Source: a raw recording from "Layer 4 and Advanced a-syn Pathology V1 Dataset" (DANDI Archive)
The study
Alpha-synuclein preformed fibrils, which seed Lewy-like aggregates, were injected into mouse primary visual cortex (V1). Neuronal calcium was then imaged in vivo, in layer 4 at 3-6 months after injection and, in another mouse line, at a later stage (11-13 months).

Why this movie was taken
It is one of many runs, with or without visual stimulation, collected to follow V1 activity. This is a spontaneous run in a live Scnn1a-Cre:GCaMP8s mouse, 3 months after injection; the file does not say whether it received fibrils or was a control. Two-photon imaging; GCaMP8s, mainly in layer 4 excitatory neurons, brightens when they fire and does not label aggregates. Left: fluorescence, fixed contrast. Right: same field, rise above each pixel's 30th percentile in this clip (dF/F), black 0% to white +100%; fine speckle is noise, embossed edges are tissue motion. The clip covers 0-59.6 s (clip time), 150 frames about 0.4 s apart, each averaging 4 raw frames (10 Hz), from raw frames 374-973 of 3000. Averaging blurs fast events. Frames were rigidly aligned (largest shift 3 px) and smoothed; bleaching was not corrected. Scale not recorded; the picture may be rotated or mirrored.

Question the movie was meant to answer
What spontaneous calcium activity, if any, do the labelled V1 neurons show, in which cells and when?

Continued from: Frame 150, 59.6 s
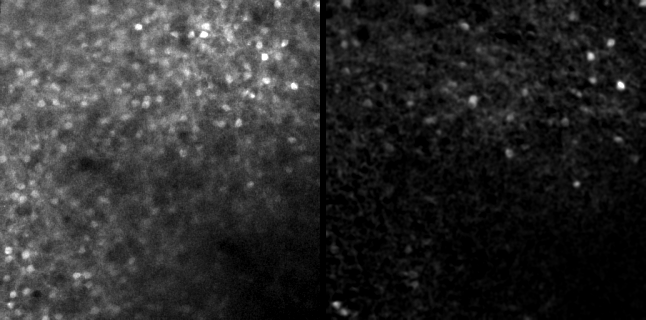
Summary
Layer 4 excitatory neurons combine thalamic input with recurrent excitation, restrained by local inhibition. When they spike, calcium entry brightens GCaMP8s until the calcium is cleared. Without a stimulus, firing passed between changing sets of cells, and the run was clearly busier at its start. In the first 10 s, 11-24 somata at a time stood at least 35% dF/F above surrounding neuropil, peaking at 5.6 s; from 18.8 s on there were never more than nine. Three neighbours overlapped from 5.6 s, and scattered cells brightened at 8.8 s then largely faded. Activity fell at about 18 s, revived in two distant cells at 22.0 s, sank by 26.4 s, resumed in local patches at 27-32 s, and was low again near 36 and 40-45.6 s. A neuron bordering the dark region stayed raised from about 37 to 45 s. A far-corner surge at 46.8 s collapsed within a second, then a patch beyond the bright cluster was active at about 50-58 s, around a deep low at 53-54 s. Motion or focus shifts probably shaped several of the wider neuropil changes.

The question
The movie answers this partly. Spontaneous activity is clear: individual somata brighten in both dF/F and raw fluorescence while their neighbours do not. The close neighbour of the central neuron at 8.8 s, the neuron bordering the dark region at 38.4-40.0 s and a neuron near the field edge at 59.6 s are strong examples. Active cells lie across the labelled field, mostly where labelling is good, with weak, intermittent activity in the dim region near 1-2, 20-25 and 49-52 s and at the end. Some bursts fade within about a second; other cells stay raised for many seconds. No population-wide somatic event is established. Spike counts, exact order and connectivity cannot be resolved, and with treatment unknown the run says nothing about alpha-synuclein's effect.

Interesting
1. Some neurons stay near the dF/F cap for seconds, such as one from 0 to 6 s and the one at the field edge from 32.0 to 39.6 s, with a dip at 36.0 s. Repeated firing is the likeliest cause: the first of these lost most of a later rise, at 25.6 s, within 0.8 s, so its calcium can clear quickly. Hyperexcitability is possible; in another cortical area, seeded mice showed more spontaneous activity (PMC8643497). Uncapped full-rate traces, targeted electrical recording and comparison between fibril-injected and control mice would test it.

2. Neighbouring somata repeatedly become active in local patches (5.6, 28.0, 50-58 s), but adjoining cells often diverge. Over this clip, frame-to-frame changes are only slightly more correlated than expected by chance at intermediate distances, so clustering is weak. Shared thalamic or recurrent input could explain it, with low confidence. The same test over all 3000 frames would strengthen it; thalamic silencing would test its source.

3. Neuropil steps down at 18.8 s and reaches lows near 26.4, 36, 40-45.6 and, deepest, 53-54 s. Slow arousal fluctuations could drive this, and similar-sized swings occur in another spontaneous run from this mouse. Confidence is low: several changes coincide with tissue shifts, bleaching was not corrected and a few lows cannot prove a rhythm. Simultaneous pupil and running records, with a calcium-independent fluorophore to track motion, would separate these.

